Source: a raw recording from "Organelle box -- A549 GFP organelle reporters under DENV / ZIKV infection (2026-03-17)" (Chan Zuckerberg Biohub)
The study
Live A549 human lung adenocarcinoma cells, each well carrying one GFP-tagged marker, were imaged in 3D every 6 h on a spinning-disk confocal, either uninfected or infected with dengue or Zika virus. For this marker the record lists 9 dengue fields (well C4) and 17 uninfected fields (wells A4, B4).

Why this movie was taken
It is one field of many in a survey of organelle markers during infection, not chosen for what it shows, so it may be uneventful. It comes from dengue well C4. Left: GFP-tagged SLC3A2, a plasma-membrane marker, as a maximum projection that may not span the full cell depth, shown reduced in size with gamma 0.7; the brightest parts can saturate. Right: label-free phase, one plane, same field. Scale 0.353 µm per pixel. Only 5 frames, at 0, 6, 12, 18 and 24 h after the first frame; filming began a few hours after virus was added, dose not given. No channel reports which cells are infected. Cells can move, divide or detach unseen between frames. Contrast is fixed; bleaching, drift and focus are uncorrected. Fields of one well may overlap and are not independent replicates.

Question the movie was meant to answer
Do the plasma-membrane marker's distribution or brightness, or cell shape, number and arrangement, change over 24 h in the dengue-infected well, and does any change differ from uninfected fields?

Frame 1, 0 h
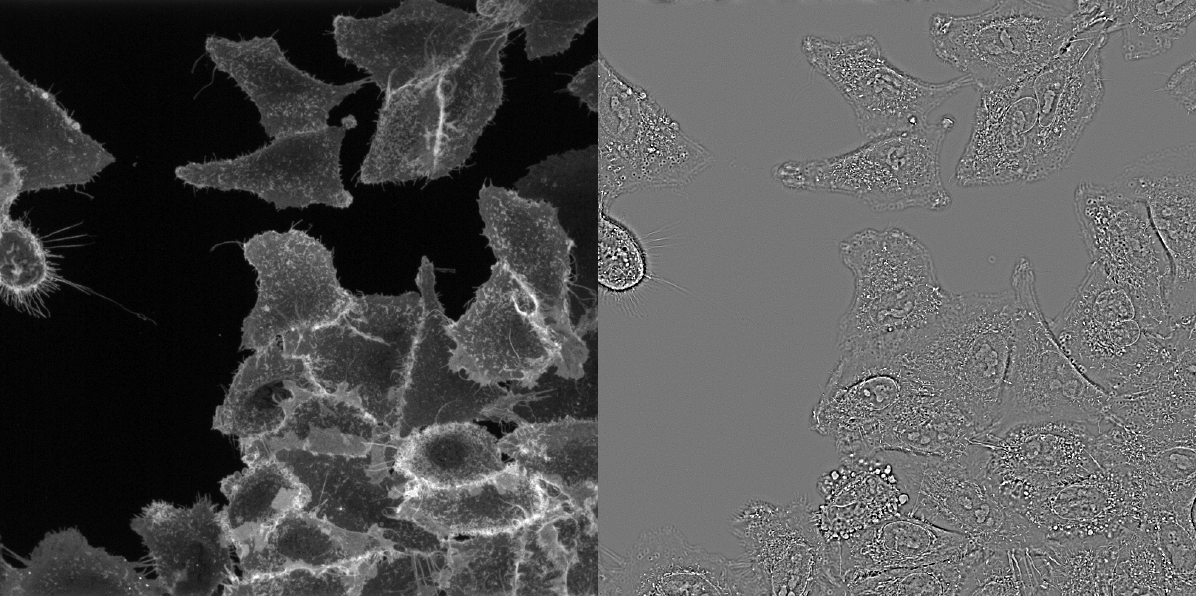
SLC3A2 (CD98hc) is the heavy chain that carries amino-acid transporters such as LAT1 to the plasma membrane, and it also binds β1-integrin tails. Its GFP tag therefore outlines the surface through which A549 cells feed, grip and touch one another. Dengue enters by endocytosis and replicates on ER membranes, so any surface change would probably be indirect, through altered glycoprotein trafficking, metabolic stress, or loss of adhesion and death.

At this first time point the marker is mainly at the surface. It fills short rods and dots, probably microvilli, and fine protrusions at free edges. It is strongest along cell contacts, where two membranes meet and stand upright, and flat bright patches probably mark lamellae overlapping neighbours. Dark centres over some nuclei may only mean the projection misses the cell tops.

Most cells are spread, with intact nuclei and nucleoli in phase, forming a crowded island beside open substrate and a few looser cells. Two differ: a rounded cell at the far edge bears long, thin fibres, probably retraction fibres from mitotic rounding or detachment, and a cell on the island's margin is covered in blebs, suggesting stress or early death. Neither can be attributed to dengue, since infection is unmarked and uninfected cultures also contain such cells.

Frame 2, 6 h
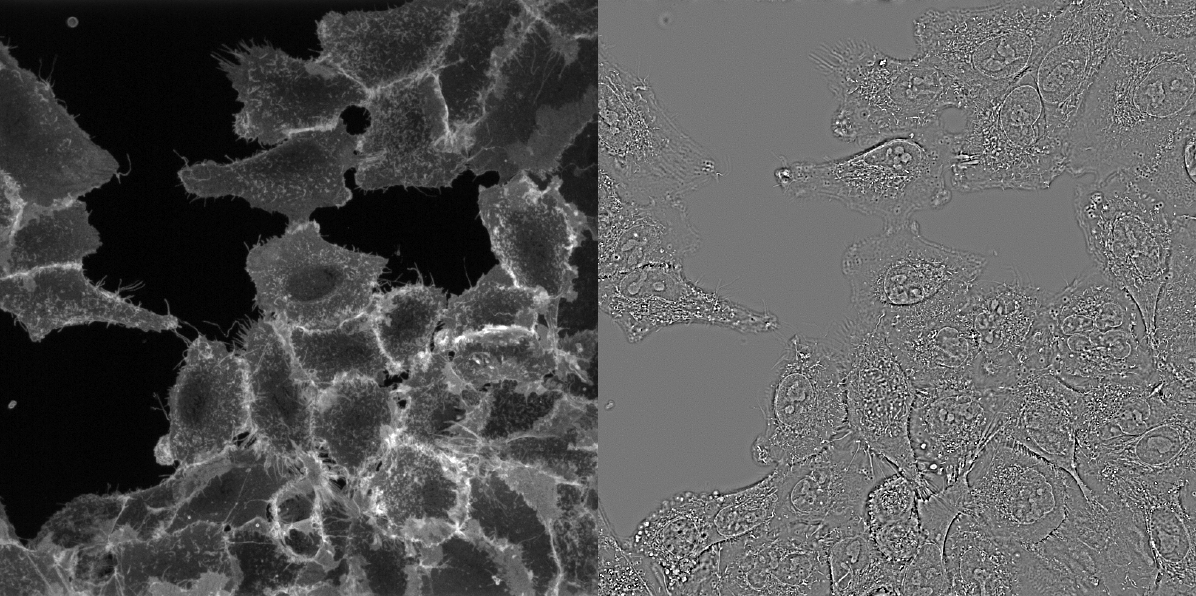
The A549 cells have spent these 6 h moving, joining up and probably dividing, with no obvious virus damage. Where the rounded, fibre-bearing cell sat, two spread cells now share an SLC3A2-rich border. This favours mitotic rounding over detachment, since daughters respread along retraction fibres (PMC7614879), although the division went unseen and a neighbour could have moved in.

The upper cells have closed up into a more continuous patch, and one of them has pushed a narrow lamella, some 10 µm wide, across the open strip onto the cell at the island's tip. This is the first bridge between the two groups, and SLC3A2 is bright where the two membranes meet. In the island, broad overlapping cells have given way to more compact, polygonal ones. The strongest border is a long ridge of SLC3A2 between two cells, each apparently with paired or lobed nuclei pressed close to it. Fine strands span small gaps, probably retraction fibres left as cells pulled apart while still attached.

SLC3A2 stays on microvilli and contacts without clear build-up inside, so its delivery to the surface appears broadly intact. The blebbing cell cannot be followed with confidence; blebbing and small rounded cells persist low in the island, so some stress continues, cause unknown.

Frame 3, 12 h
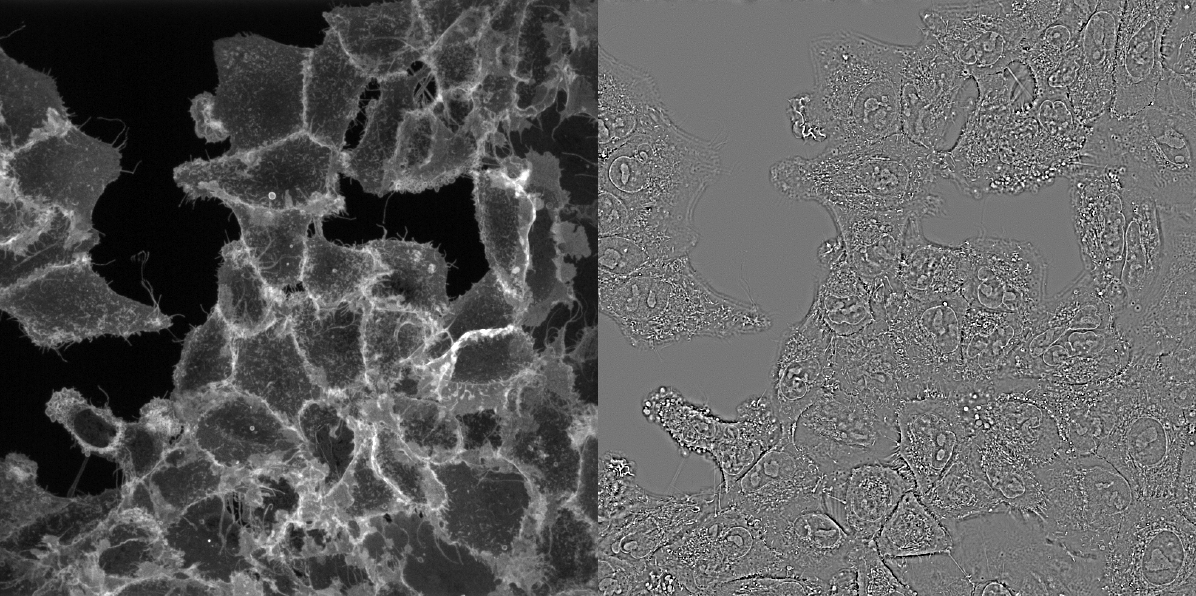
The A549 population is filling its open ground, so growth and migration still outpace any loss: cells now cover about 79% of the field, up from about 71% at 6 h. The narrow lamellar bridge made by 6 h between the upper patch and the island has become a broad cell-filled junction. Where one wide cell stood at the island's tip, several smaller cells share SLC3A2-rich borders. Division probably contributed, helped by crawling from crowded areas, but 6 h steps hide both. The SLC3A2-rich ridge in the island persists between what look like the same paired nuclei, so this contact has held while neighbours rearranged.

SLC3A2 remains on microvilli and contacts, with no obvious loss or internal build-up, so most cells probably still deliver it to the surface. Small rings on some cells are weak evidence for endosomes, since one lay over bare substrate at 6 h.

A few cells look stressed. One or two at the island's lower margin are contracted and coarsely granular in phase; they are probably the granular, bleb-edged cells spread along that margin at 6 h, since a strand still ties them to the cells there. A rough, marker-positive body at the corner of the upper patch is more likely a folded, retracting cell edge than a dying cell, because a small ruffled corner was already there at 6 h and it contains no nucleus. Dengue could contribute to the contraction, but ordinary culture stress would look similar.

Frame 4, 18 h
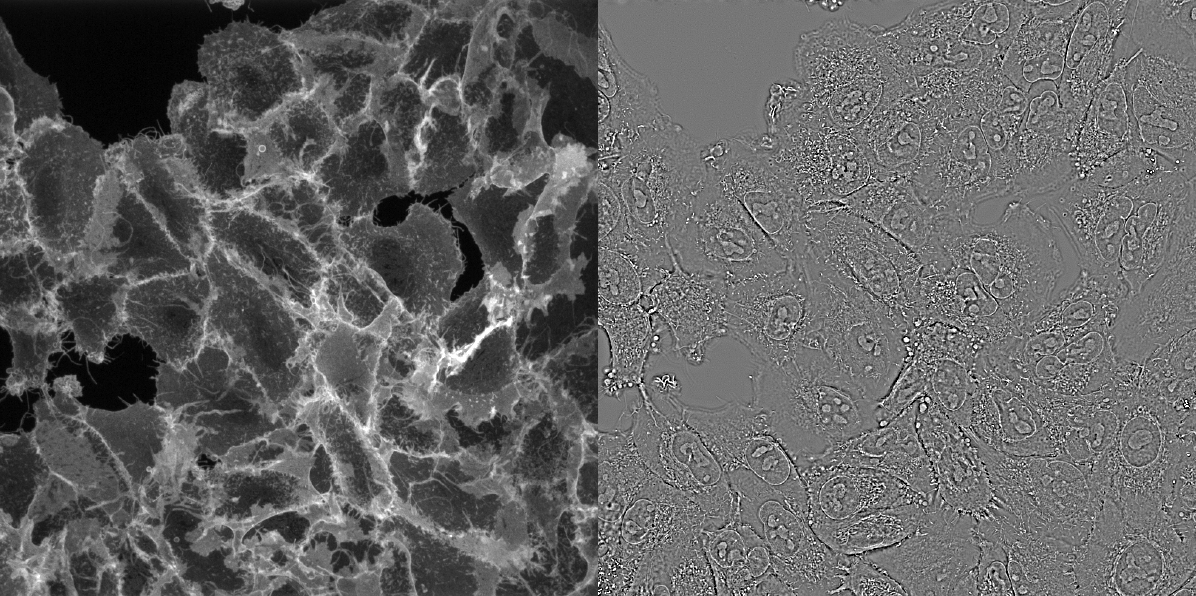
The A549 cells have closed most of the open channel between the island and the group beside it, so motility and spreading remain robust at the population level. Cells from the two sides now meet along SLC3A2-rich borders, and a cell facing the inner gap has spread a broad lamella that narrows it to a crescent. Crossing tens of micrometres in 6 h fits crawling and spreading into free space, with unseen divisions perhaps contributing.

The new contacts are ragged, with bright overlapping lamellae and long fine fibres lying across neighbours. These are probably protrusions and retraction fibres of cells still jostling. Extra brightness there probably reflects stacked membranes rather than more SLC3A2.

The contracted, granular cell at the island's margin is no longer identifiable, and spread cells now occupy its site. It may have respread, moved or died. A small folded, marker-positive body near there is weak evidence for a remnant, since similar bodies already sat on cell edges at 12 h. Most nuclei look intact, and SLC3A2 shows no clear internal build-up. In one A549 study dengue-induced death became prominent only at about 48 h (PMC3817122), so this does not exclude infection.

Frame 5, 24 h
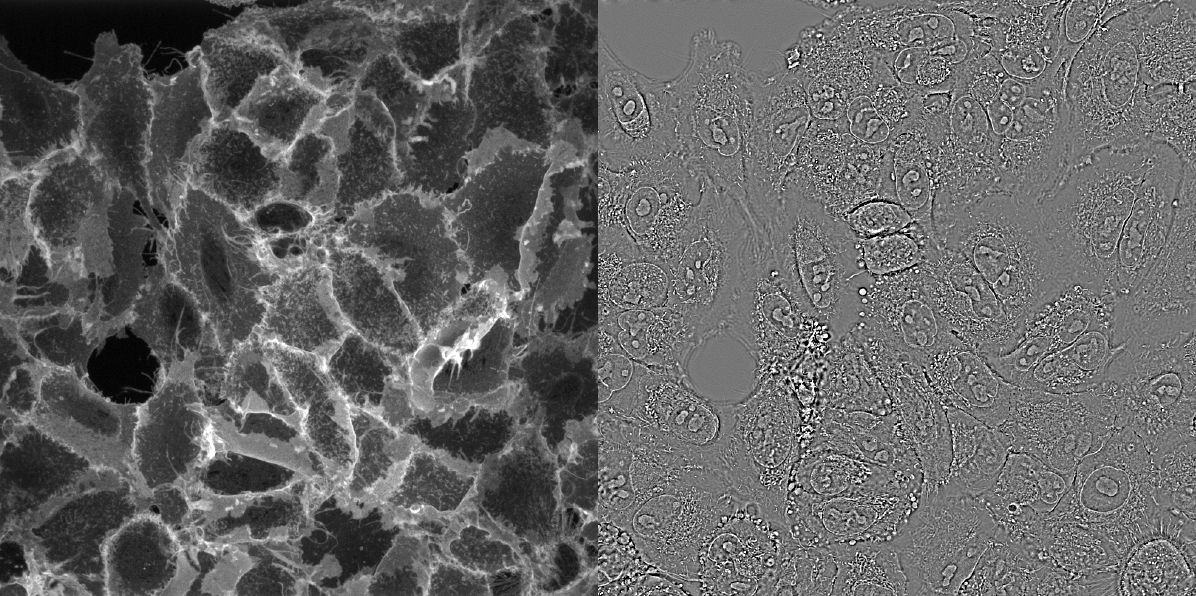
The A549 cells have nearly completed their sheet, now covering about 95% of the field. The broad cell's crescent gap is covered by lamella, and cells have advanced into the open ground at the upper edge. The ragged gap on the other side has become a smooth, nearly circular hole about 23 µm across, but its area fell only from roughly 550 to 410 µm². Most of the change came from one side, where a spread cell now fills the gap's narrow lobe, while a protrusion beside it withdrew and the other margins barely moved. Crawling therefore explains much of the rounding; actomyosin tension could have smoothed the rim.

Two small, compact cells lie side by side near the centre, probably recent daughters, although crowding could also shape them. A rounded cell with radial fibres at the lower margin may be entering mitosis or detaching.

SLC3A2 remains on contacts and on microvilli, which look denser on several central cells; compaction or a shift in focus could explain that. The persistent bright ridge, still between the same paired nuclei, has broadened and probably reflects folded, stacked membrane. The most extensive refractile patch of the movie, about 45 µm long, now runs between cells, and several lower cells have beaded, bleb-like rims, suggesting local blebbing, debris or a death. No widespread death or internal marker build-up appears. Growth and rearrangement dominate over 24 h. Uninfected fields also fill in and contain compact pairs, rounded cells and refractile clusters, so none of these can be assigned to dengue.

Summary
SLC3A2 carries amino-acid transporters to the A549 surface and binds β1 integrins, so its tag outlines the membrane these cells use to feed, grip and meet neighbours. At 0 h, spread cells formed a crowded island and looser groups beside open substrate, with the marker on probable microvilli, protrusions and contacts. By 6 h, two spread cells occupied the site of a rounded, fibre-bearing cell, consistent with unseen division; much of the island was more compact, and a narrow lamella from the upper patch had reached the island's tip. By 12 h, smaller cells had filled out that bridge, while contracted, granular cells at the margin suggested local stress. By 18 h, cells had crossed most of the channel and met through ragged, overlapping lamellae. By 24 h, the sheet was nearly complete, leaving a small round hole and some open ground at the upper edge. Crawling, spreading and probably division drove this. Blebs and granules indicate limited stress or death, of unknown cause; several rough bodies look more like folded cell edges.

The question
The movie answers this partly. Cell arrangement clearly changed: cell cover rose from about 57% of the field at 0 h to 71, 79, 91 and 95%, with more cells in the field and more compact shapes, though migration and division cannot be separated. SLC3A2 stayed mainly at the surface in all five frames, with no obvious loss or internal build-up. Typical signal over cell-covered area rose about 15%, which overlap, display saturation, focus and projection could explain, so nothing follows about amount per cell.

Three uninfected fields changed in the same direction, with cover rising to 94–100% and signal by about 19–74%; those with the larger rises ended more crowded. Two other fields of the dengue well reached 94 and 74% cover, with signal up about 5% and down about 19%. This movie's cell cover and arrangement therefore show no clear difference from uninfected fields, and its signal is close to theirs at similar crowding. The weaker signal change in the dengue well is only a hint: few fields were compared, fields of one well are not independent, infected cells are unmarked, and filming began after virus was added.

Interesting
1. An SLC3A2-rich ridge stands at one contact from 6 to 24 h, between two sets of paired or lobed nuclei that stay together, and ends as a thick, folded band. It could be stacked lamellae or a stable membrane fold, or local SLC3A2 enrichment. Persistence is fairly certain, its nature is not. Full z-stacks with a second membrane dye would separate these.

2. The ragged gap at 18 h becomes a nearly circular hole by 24 h, losing only about a quarter of its area. One spread cell filled its side lobe and a protrusion withdrew, while other margins barely moved, so crawling did much of the work; rim tension from actomyosin may have smoothed the edge, as in other epithelia where both act together (PMC4510701). The rounding is clear, the mechanism a guess. Frequent imaging of actin and myosin, with rim ablation or myosin inhibition, would test it.

3. Refractile granules line a junction at 18 h, and a denser patch about 45 µm long lies between cells at 24 h while the sheet stays closed around it. A dying cell might be being squeezed out, or debris may be collecting; they may be different clusters. All three dengue-well fields had more strongly refractile area at 24 h than at 18 h, but a focus change may add to this, and one uninfected field held a larger patch at 18 h. Confidence in any link to dengue is low. Caspase and membrane-integrity dyes, with dengue antigen staining, would test it.

